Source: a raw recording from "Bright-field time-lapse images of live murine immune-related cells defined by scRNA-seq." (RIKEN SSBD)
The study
The depositors filmed single live mouse cells in bright field, isolated each with an automated cell picker, and assigned its type by single-cell RNA sequencing. One set covers three cell lines (T cell, leukemia, hematopoietic progenitor), the other primary blood mononuclear cells.

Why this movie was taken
It is one of many recordings in the three-line set, imaged as a mixture (inferred from the file name), and was not chosen for any event. This cell was typed as the hematopoietic progenitor line. No treatment or control is recorded; medium, temperature and substrate are unknown. Transmitted light, Nikon Ti2-E, 20x objective, one focal plane; grey level is optical contrast that depends on focus, not a reporter. 30 frames, 1 min apart, 0 to 29 min, none dropped or averaged. The field is a 32 x 32 µm crop, enlarged 4x from 100 x 100 px (0.08 µm per pixel as shown), so fine detail is limited. The crop appears re-centred on the cell in each frame (inferred), so travel across the dish cannot be read. No printed clock or scale bar.

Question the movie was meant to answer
The record states none for this cell; in general, what do the outline, size, position in the crop and internal texture of a live cell of known type look like over about half an hour, and do they change?

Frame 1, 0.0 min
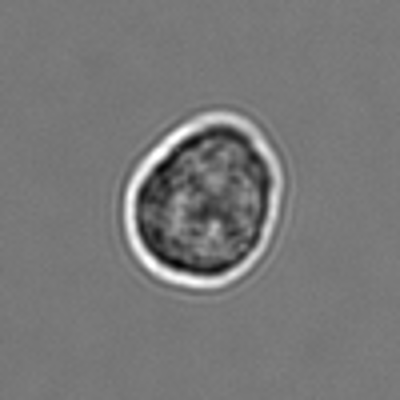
The subject is one live mouse hematopoietic progenitor cell, identified afterwards from its transcriptome. Progenitor lines typically grow in suspension, with a large nucleus filling much of a thin cytoplasm packed with ribosomes and mitochondria. Beneath the membrane, an actin-myosin cortex sets the shape: even tension rounds the cell, while local weakening of the cortex, or new actin assembly, lets part of the surface bulge. The half-hour recording can show whether this cell keeps its shape, size and internal arrangement, or remodels, divides or dies.

At the start the cell appears intact. Its margin is continuous and refractile, and it measures roughly 11 by 13 µm, a plausible size for a progenitor. It is not a perfect sphere: it narrows toward one end, with a nearly straight flank on one side and a slight shoulder on the other, so cortical tension is probably uneven, although light contact with the dish could also shape it. No blebs, spread lamella or cleavage furrow are visible. The mottled interior probably combines chromatin, organelles and granules; in unlabelled transmitted light at this resolution, I cannot assign individual patches or trace the nuclear boundary. A single frame cannot tell whether the tapered shape is stable or a moment in active movement.

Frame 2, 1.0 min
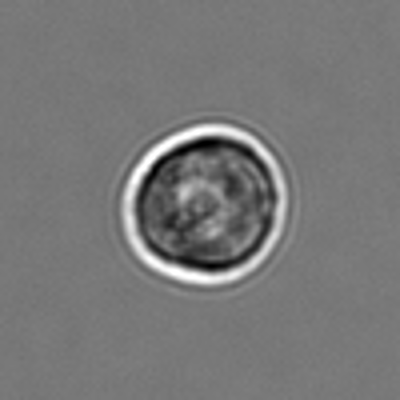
The progenitor cell rounds up within a minute: its tapered end pulls in and the opposite axis widens slightly, leaving it about 12 µm across in both directions. The tapered shape was therefore not fixed, which makes a passive, rigid deformation unlikely. Probably the actin-myosin cortex drew the weaker or protruding region back and evened out its tension. The projected area falls only a little, so redistribution of cytoplasm fits better than marked swelling or shrinkage, although volume cannot be measured here. A free cell tipping its long axis toward the viewer could also look rounder, and one interval cannot exclude that.

The interior is rearranged too, with paler material now around the centre and thin arcs beneath one side of the margin. Organelles may have been carried along by the shape change, but rotation or a focus shift could contribute. The margin stays continuous, with no furrow or separated bleb, so rounding alone does not indicate mitosis or death.

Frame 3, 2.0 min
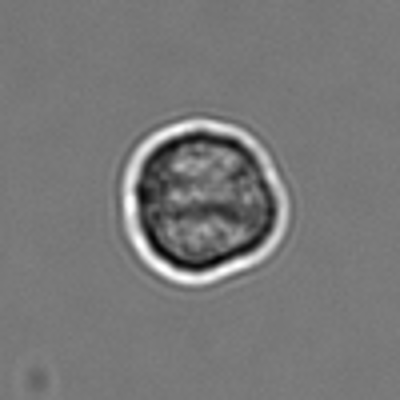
The progenitor cell loses its rounded shape within the next minute, so the rounding was brief and not the start of a lasting state. A blunt bulge now stands out on one flank, with flattened to slightly concave stretches on either side and a faint corner at another point. Rotation of a smooth ovoid would not create these concavities, so active cortical remodelling becomes more likely, though an already lobed cell turning over could still show them. Probably the cortex contracts more strongly beside the bulge while that region yields or assembles new actin. The overall span stays near 12 µm, giving no sign of marked swelling or shrinkage.

Inside, the paler centre has given way to a dark curved band with mottled paler material on both sides. It could be a nuclear fold, cytoplasm between nuclear lobes or aligned chromosomes; one unlabelled focal plane cannot decide. The irregular outline does not favour mitotic rounding, and the band would have to persist to suggest a metaphase plate.

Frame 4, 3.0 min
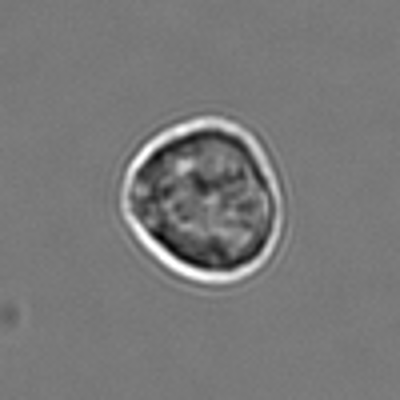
The progenitor cell keeps remodelling rather than settling: the blunt bulge and its flanking concavities have smoothed out, and the opposite side now narrows to a rounded corner between two straighter flanks. Probably cortical tension evened out around the old bulge while the opposite region yielded or was pushed out by new actin assembly, so the weak site shifts around the cell within a minute. A lobed cell turning over could also exchange one profile for another, and the two could combine. No process extends far enough to count as a leading edge, and the span stays near 12 to 13 µm, so the cell is mainly redistributing its contents.

The curved band did not persist. Scattered dark patches and pale spots replace it, which weakens the metaphase-plate reading, although turning could hide a plate seen edge-on. A transient fold or gap between organelles now fits better. The margin remains continuous, without blebs or a furrow.

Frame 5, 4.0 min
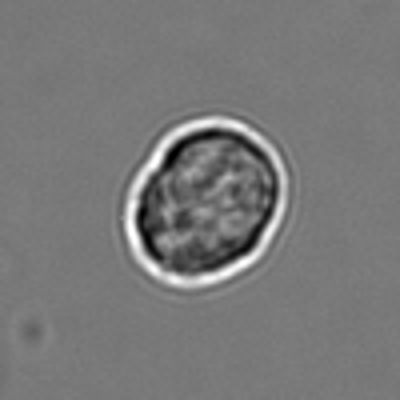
The progenitor cell shifts its deformation again: the rounded corner of a minute ago has broadened into a smooth end, and the cell is now an ovoid of roughly 11 by 14 µm with a distinct notch on one flank. The opposite flank is flattened to faintly concave, so the two together suggest a shallow waist across the long axis. Probably a local band of cortical actin and myosin is pulling inward there while both ends yield. Other motile blood cells can form such constrictions as they change shape, though a lobed cell turning could also bring an existing groove into profile.

A waist also raises the possibility of an early cleavage furrow. The indentation is uneven and shallow, the preceding outlines were irregular, and no two separated chromosome masses can be recognised, so transient cortical contraction fits better. A furrow should persist and deepen on both sides. The mottled interior is reshuffled again, and the margin remains continuous.

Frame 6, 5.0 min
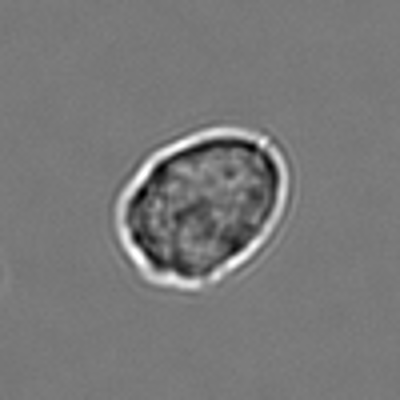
The progenitor cell releases its waist within a minute and stretches further: the notched flank is now gently convex to straight, and neither side has deepened. This argues against a cleavage furrow and fits a transient cortical contraction that relaxed, although turning could have carried the notch out of profile. The outline otherwise carries over from the previous minute, with the long axis tilted by only about 15° and the ratio of length to width rising from about 1.2 to 1.3. The cell is now about 14 by 10.5 µm, its most elongated shape so far. Its projected area hardly changes, so contents are probably being redistributed along the axis.

The surface has become uneven near the ends. One end shows a small indentation, with a dark line running inward from it toward the centre, probably a surface fold or a groove between cytoplasmic lobes. A tiny bright point marks the margin near the other end and could be a small membrane projection or an adhering particle. The refractile rim fades beside the indentation, but the preserved interior contrast gives no sign of rupture; local thinning or tilt of the edge is more likely.

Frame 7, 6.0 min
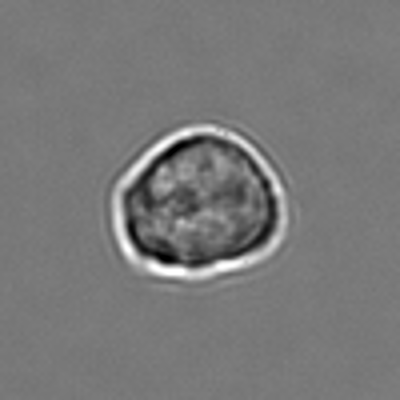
The progenitor cell trades its ovoid for a domed, three-cornered outline, with two straight flanks meeting at a rounded top and blunt corners at either end of a broad, gently wavy base. It is now roughly 14 by 12 µm, with no clear change in size. Probably the cortex pulls the flanks taut while the corners yield, continuing the minute-scale shifts in tension. Turning could contribute, but a smooth ovoid turning rigidly would not produce these corners.

The small indentation and the dark line running in from it are gone, which fits a transient surface fold better than a lasting division between lobes. The faded stretch of rim is distinct again, further weakening any suggestion of rupture. The bright marginal point is also lost, so it may have been a retracted projection, or a particle that detached or left focus. Broken dark patches now cross the middle, too irregular to call a chromosome plate.

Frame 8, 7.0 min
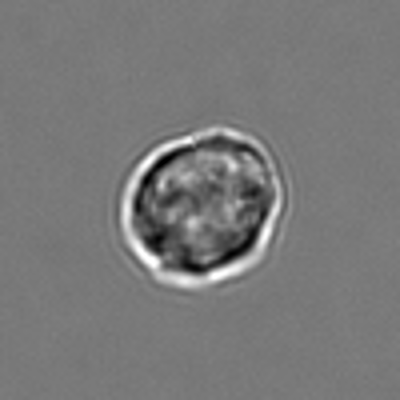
The progenitor cell draws in its blunt corners, so the three-cornered outline also lasted no more than a minute or two, but it does not round up. It is an irregular oval of about 13 by 11 µm, with its long axis back near the direction it had at 5 minutes. Its projected area falls by about 5 percent, which reshaping or tipping in depth could explain without loss of volume. Probably cortical tension has evened out at the corners while the cell remains drawn out along one axis.

The surface is far from smooth. Two low bulges now lie roughly opposite each other, each starting at an abrupt step in the margin, and a blunt angle remains on a third side. The sharp steps suggest a boundary between taut cortex and a patch that has yielded, possibly a shallow bleb where membrane lifts off the cortex, although a fold or overlapping lobe seen edge-on would look similar. Neither bulge has pinched off, and the mottled interior stays contrasted, so nothing here indicates death. The broken dark patches across the middle have dispersed, giving no support for a chromosome plate.

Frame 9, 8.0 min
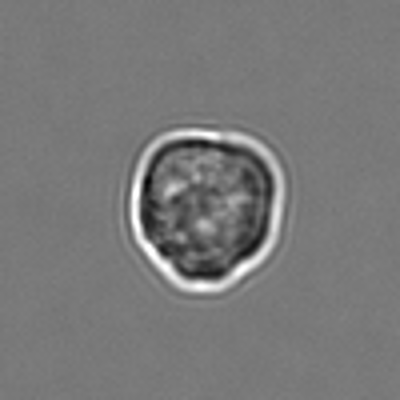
The progenitor cell now concentrates its deformation at one site: a short, blunt lobe about 4 to 5 µm wide stands out where one of the two low bulges lay, between a nearly straight flank and a slightly concave one. The opposite bulge has blended into a rounded contour, leaving only a faint step in the rim. Probably cortex on either side of the lobe contracts while its tip yields and cytoplasm is pushed in, although new actin assembly or a turning lobe could look similar.

The abrupt step beside the lobe is gone and its rim is now continuous with the rest of the cell. It could be a broad bleb or an actin-filled protrusion; its dark, featureless tip could mean few organelles, but edge optics also darken that zone. The cell spans about 12 by 13 µm, with no clear change in size. The mottled interior remains contrasted, and a one-ended lobe does not suggest cleavage.

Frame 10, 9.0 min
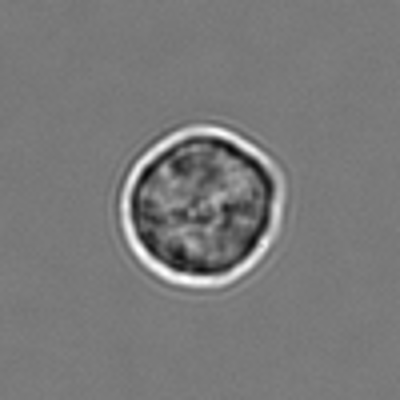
The progenitor cell takes its lobe back in within a minute and rounds up again, now spanning about 13 µm both ways. Probably contractile cortex re-formed or tightened under the lobe and pushed its cytoplasm back into the body, which widened slightly as the lobe disappeared. In other cells, blebs swell within tens of seconds (PMC9337749) and retract over 1 to 2 minutes as a new actin-myosin cortex contracts beneath the membrane (PMC4632591). The timing here is compatible with that, but an actin-filled protrusion could collapse as fast, and the lobe could also have turned out of profile.

Tension is still not uniform: a low, blunt shoulder with a fainter rim remains on one side, next to a flattened flank. A tiny bright point has reappeared in the margin nearby, too small to tell membrane from particle. Broken dark patches again cross the middle, but they are patchy and reach close to the margin, so they do not suggest a chromosome plate; rounding would have to persist to suggest mitosis.

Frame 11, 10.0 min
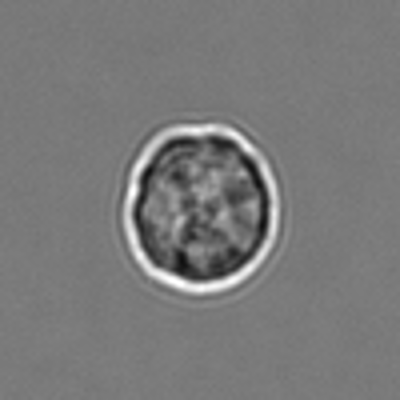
The progenitor cell does not hold its latest rounding: within a minute it becomes slightly oval, about 12 by 13.5 µm, with several shallow dents around its margin. Rounding therefore again fails to persist, as mitotic rounding should. The blunt shoulder has smoothed into a convex flank, while small indentations appear at one end, on the shoulder beside it and on the opposite flank. Probably several small patches of cortex are now pulling inward at once, instead of one region yielding as a lobe. Slack membrane folding as the surface reshapes could look the same. None of the dents is deep or paired enough to suggest a furrow.

A couple of dark patches near the ends lie close to where similar ones lay a minute ago, but the interior as a whole does not keep its pattern. The cell may therefore have turned, or its organelles may have been stirred, as the outline changed; the patches alone cannot separate the two. The broken patches across the middle have dispersed, further weakening a chromosome plate.

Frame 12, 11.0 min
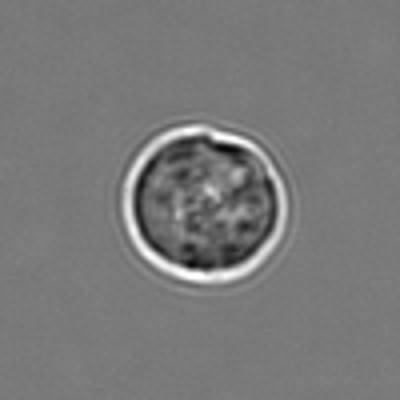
The progenitor cell evens out most of its surface once more, pulling in along its long axis and widening across it to about 13 µm both ways. The dents on the flank and shoulder have filled out, while the shallow one at the end has sharpened into an abrupt step. From there, a stretch of margin about 5 to 6 µm long runs to a second, fainter break in the rim. The paired breaks recall those at 7 minutes and probably bound a patch whose cortex differs from its neighbours in tension or membrane attachment. A shallow bleb, a fold or an overlapping lobe remain possible.

Inside, several dark patches and the thin arcs near the stepped end keep roughly their positions, although the opposite side is rearranged. The outline has thus been redrawn while much of the interior stayed in place, which favours cortical reshaping over large-scale rolling for this minute. The single step has no matching indentation opposite, so it does not suggest a cleavage furrow.

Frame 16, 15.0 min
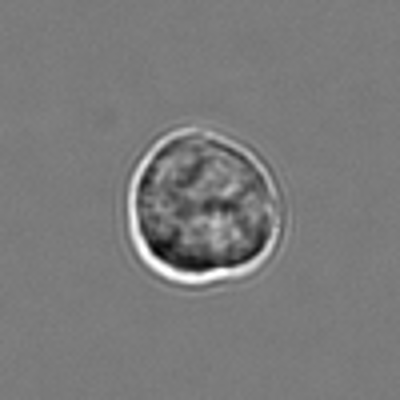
The progenitor cell becomes more compact over these four minutes, staying close to round overall while small deformations come and go at its margin. Its projected area falls by about 5 percent by 14 minutes, to a profile near 12 µm across. A cell drawing itself toward a sphere would show this without losing volume, although focus could contribute because the rim also dims. The stepped patch flattens within the first minute as a blunt corner pushes out at the opposite end. That corner is drawn in a minute later, a low bulge with a flattened flank forms beside its former site, and by 15 minutes this has given way to a shallow notch opposite a tapered end. Probably cortical tension is fairly even, with brief local yielding. The stepped patch never pinched off, so it was a transient bleb or fold.

The one-sided notch does not suggest cleavage. A dark band across the middle appears at 12 minutes, breaks up, and a shorter one returns at 15, fitting a fold or organelle gap better than a chromosome plate. The interior pattern carries over only weakly for the first two minutes and then changes, so turning is possible later. The rim thins along the flank where it has usually been faintest, probably through tilt.

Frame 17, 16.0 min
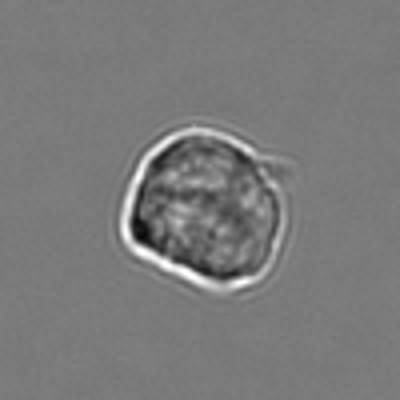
The progenitor cell puts out its first thin process: a faint, tapering sheet or spike, about 2 µm wide at its base, reaching some 3 to 4 µm beyond the flank where the rim was already thin a minute ago. Its low contrast suggests thin cytoplasm with few organelles, unlike the thick, blunt lobe at 8 minutes. Probably actin assembly is pushing membrane outward as a small lamella or filopodium, but a membrane tether pulled out by contact with the dish, or attached debris, could look similar. The rim at its base is broken and beaded, perhaps a small ruffle or fold.

On roughly the opposite side, the notch has given way to a long, nearly straight flank ending in a blunt corner, probably under cortical tension. This could be brief front-rear polarity, but re-centring hides any travel. The compact phase has ended: the cell lengthens from about 12 to 13 µm and its projected area grows by roughly 8 to 10 percent. Drawing out or flattening would do this without swelling. The dark patches inside have shifted again without forming a stable plate.

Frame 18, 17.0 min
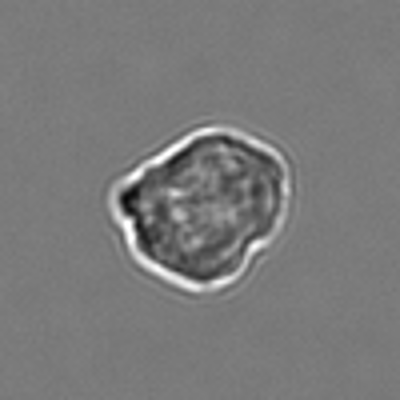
The progenitor cell loses its thin process within a minute, leaving a smooth blunt corner on that side. The process therefore did not mature into a stable leading edge: probably its actin collapsed and the membrane was drawn back, although it may have left focus or, if it was debris, detached.

On the roughly opposite side, where the blunt corner lay, a small snout about 2 to 3 µm wide now stands out, with a step at its base. It emerges about 35° from the corner, so it may be the same yielding site pushed further out or a new one. Its interior is dark, which could mean few organelles, but the cell is usually darker beneath the margin on this side, so shading may explain it. The brief polarity I suggested remains unproven.

A distinct notch now cuts into another flank beside a low bulge, and a pale arc runs inward from it beneath the bulge. This could be a fold or the old cortex at the base of a broad bleb. The opposite flank has only a faint kink, so a furrow is unlikely. At about 14 by 12 µm, the cell shows its largest profile so far, about 12 percent above that at 14 minutes; elongation and flattening could account for this without swelling.

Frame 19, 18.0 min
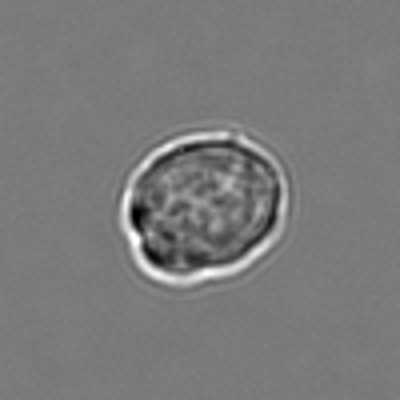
The progenitor cell withdraws its snout and fills out the deep notch within a minute, becoming a smoother oval of about 13 by 12 µm. Probably cortex tightened around the snout while the notched region relaxed; turning could contribute. The notch's disappearance further weakens a furrow, and the smaller profile alone does not show volume loss.

The deformation has not ended. A dark patch still lies beneath the margin on the snout's side, so it may be the snout's drawn-back contents, though edge optics also darken that zone. Beside it, a new low bulge about 6 µm wide sits between a small notch and a shallow dent, probably another patch of yielding cortex or a broad bleb. A small break in the rim on the far side could be a fold.

A pale arc still follows the margin inside the region where the notch was. If it is the same arc, it need not be the base of a bleb; a nuclear edge or internal fold is also possible.

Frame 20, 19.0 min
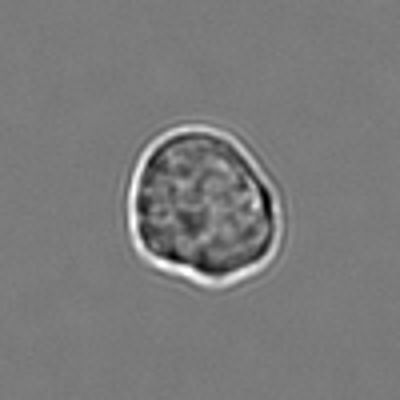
The progenitor cell tautens one flank and narrows its bulge, ending as a dome with a nearly straight side and a small pointed prominence beside a shallow dent. Probably cortex contracts along the straight flank and at the dent while the prominence yields. Two dark patches straddle this dent, much as two straddled the small notch a minute ago, about 45° further round. The rest of the interior has not turned by the same angle, so rotation of the whole cell is poorly supported. A shifting or newly formed site of contraction fits at least as well, with the patches formed by the fold itself.

At the corner ending the straight flank, a dark, featureless crescent has appeared under the margin, bordered inside by a pale streak. It lies on the side where the cell is usually paler, so fixed shading is an unlikely cause. It may be organelle-poor cytoplasm filling a shallow bleb, or an overlapping fold. The streak could be the earlier arc, moved. The span, about 12 by 13 µm, shows no clear volume loss, the far rim break is gone, and nothing resembles a two-sided furrow.

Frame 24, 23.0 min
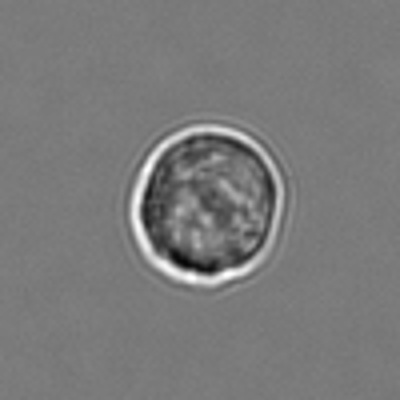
The progenitor cell pushes out one lobe, draws it back and rounds up again, still without settling. By 20 minutes the prominence and dark crescent have gone, supporting a transient bleb or fold, and a blunt corner has emerged on another side. It broadens into a lobe over the next two minutes, then evens out by 23 minutes, leaving a nearly round cell of about 12 by 13 µm. Probably cortex yields locally, then regains tension.

At 22 minutes the rim fades along roughly a third of the margin, with faint arcs inside it. This exceeds the usual faintness of that side, so it could be a thin lamella, a broad bleb or a tilted edge. Its recovery within a minute, with interior contrast retained, argues against rupture.

Dark patches stay on the same general side throughout and end beside a slightly wavy margin. That side of the cell has been the darker one for most of the recording, so their position says little about whether the cell turned. Neither a furrow nor a stable chromosome plate appears.

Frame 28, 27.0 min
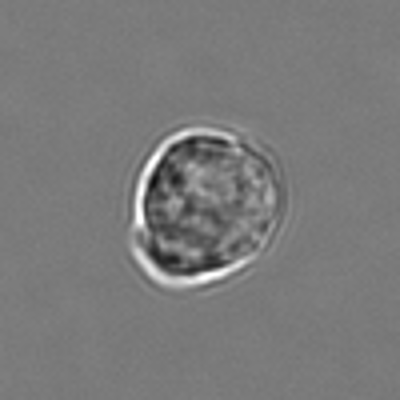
The progenitor cell leaves its latest rounding within a minute, again unlike mitotic rounding. At 24 minutes a dark, featureless crescent about 5 to 6 µm long lies beneath one flank, bordered inside by a pale arc, while a low bulge forms roughly opposite. The crescent resembles that of 19 minutes, lies on the same usually paler side and largely disappears within a minute. Probably cytoplasm poor in organelles briefly filled a shallow bleb, though a fold or edge optics could look similar.

After near-rounding at 25 minutes, the cell lengthens to about 12 by 14 µm, with a tapered end and a notch near the other, then shortens. The notch seems to persist and sharpen into a lip-like step by 27 minutes, suggesting sustained local contraction or folded membrane. The rim roughly opposite fades beyond its usual weakness on that side, as at 22 minutes, through thinning, a broad bleb or tilt. Because the same side fades each time, tilt or uneven illumination probably exaggerates it. This side has no matching indentation, so a cleavage furrow remains unlikely, and the retained interior contrast gives no sign of rupture.

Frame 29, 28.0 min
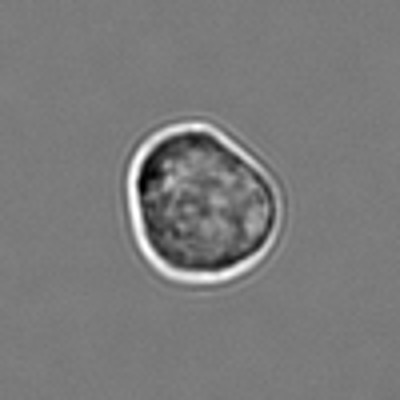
The progenitor cell smooths out its lip-like step within a minute, so the local contraction or membrane fold there lasted only a few minutes and did not become a furrow. The rim roughly opposite, faded a minute ago, is again continuous, and the interior keeps its contrast. This supports a transient bleb, thin edge or tilt over rupture.

Part of that formerly faded side is now a straight flank about 6 µm long, ending in a blunt corner. Probably the cortex regained tension where it had yielded; in other cells, actin and myosin reassemble beneath a bleb and pull it flat. Turning or a focus shift could also restore the rim and change the profile.

A dark patch has gathered beneath the margin across from the flank, and a pale patch lies near the rounded end, but neither can be assigned to an organelle. The span, about 12 by 13 µm, gives no sign of swelling or shrinkage.

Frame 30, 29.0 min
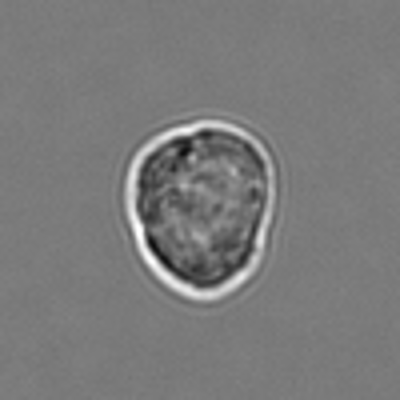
The progenitor cell ends the recording still remodelling, lengthening within a minute to about 12 by 14 µm with one tapered end. The straight flank of a minute ago now bulges outward, and a small step marks its boundary close to the former blunt corner. Probably cortex that had been taut yielded again there, perhaps as a broad, shallow bleb, although turning could also replace this profile.

A compact dark spot with a bright neighbour lies beneath the step. It may be the dark patch seen earlier, shifted about 4 µm around the margin, or folded membrane. Slight dents on both flanks toward the tapered end recall the waist at 4 minutes; they are shallow and off-centre, so a furrow is unlikely, but no later frame can test this.

Over 29 minutes the outline changed almost every minute, usually bearing little resemblance to that of the minute before, while the span stayed near 11 to 14 µm. The cell neither divided nor showed clear signs of death, fitting a live cell with a restless cortex.

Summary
The mouse hematopoietic progenitor cell remodels its surface almost every minute for 29 minutes while keeping a similar overall size. In such cells an actin-myosin cortex beneath the membrane sets shape: even tension rounds the cell, and local weakening or new actin assembly lets a region bulge. That probably explains the changes here, although turning in suspension could also change the profile.

The tapered cell rounds at 1 min, bulges at 2, forms a shallow waist at 4, loses it and is most elongated at 5. It is still an irregular oval at 7, extends a blunt lobe at 8 and is nearly round at 9. From 11 to 15 min it stays compact, with only small dents and corners. It then lengthens, with a thin process at 16 min and a small snout and its largest profile at 17. Another lobe grows and retracts between 20 and 23 min, and a lip-like step comes and goes by 28. The cell ends as a tapered ovoid. No rounding lasted more than a few minutes, no furrow deepened and no stable chromosome plate appeared, so division was not seen. The recovering rim and retained interior contrast give no clear sign of death.

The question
The movie answers partly. The outline clearly changes: it is tapered at 0 min, ovoid at 5, nearly round with shallow dents at 10, oval with a low bulge at 18 and tapered again at 29. Outlines a minute apart resemble each other, on average, no more than unrelated ones. The span stays about 11 to 14 µm and the projected area mostly within about a tenth of its mean, without obvious swelling or shrinkage, but one focal plane cannot give volume. The mottled texture persists while its pattern is rearranged, and focus or turning may contribute; nuclear and organelle boundaries cannot be assigned. The rim is usually weaker on one side of the field and the zone beneath it usually darker on the other, so lasting left-right differences should not be read as cell polarity. The cell stays near the crop centre, but probable re-centring means its travel cannot be read. One cell cannot show whether this behaviour is typical: another recording of the same line shows a smoother body carrying a necked lobe, or attached body, for the whole half hour.

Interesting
1. Blunt protrusions usually disappear within one to three minutes, and some have dark, featureless tips or crescents (8, 17, 19, 24 min). They could be blebs that refill with cortex; in other cells blebs retract over 1 to 2 minutes (PMC4632591). The crescents at 19 and 24 min lie on the usually paler side, so fixed shading does not explain them; it may explain the dark snout at 17. I am moderately confident of the comings and goings, less so of blebbing. Imaging every few seconds with membrane and F-actin markers, with and without myosin inhibition, would test this.

2. From 10 to 11 min the outline is redrawn while much of the interior pattern stays in place, which favours cortical reshaping over rolling at that moment. In contrast, dark patches beside a dent appear about 45° further round between 18 and 19 min, but the rest of the interior does not turn with them. One-minute sampling cannot tell a travelling zone of contraction from separate ones. My confidence is moderate for the first and low for the second. Faster three-dimensional imaging of labelled nucleus and myosin would separate them.

3. A single thin process at 16 min, opposite a straight flank, could be a failed attempt at polarity, or a tether or debris. My confidence is low. Uncropped tracking with an actin reporter, on adhesive and non-adhesive substrates, would show whether such processes precede movement.

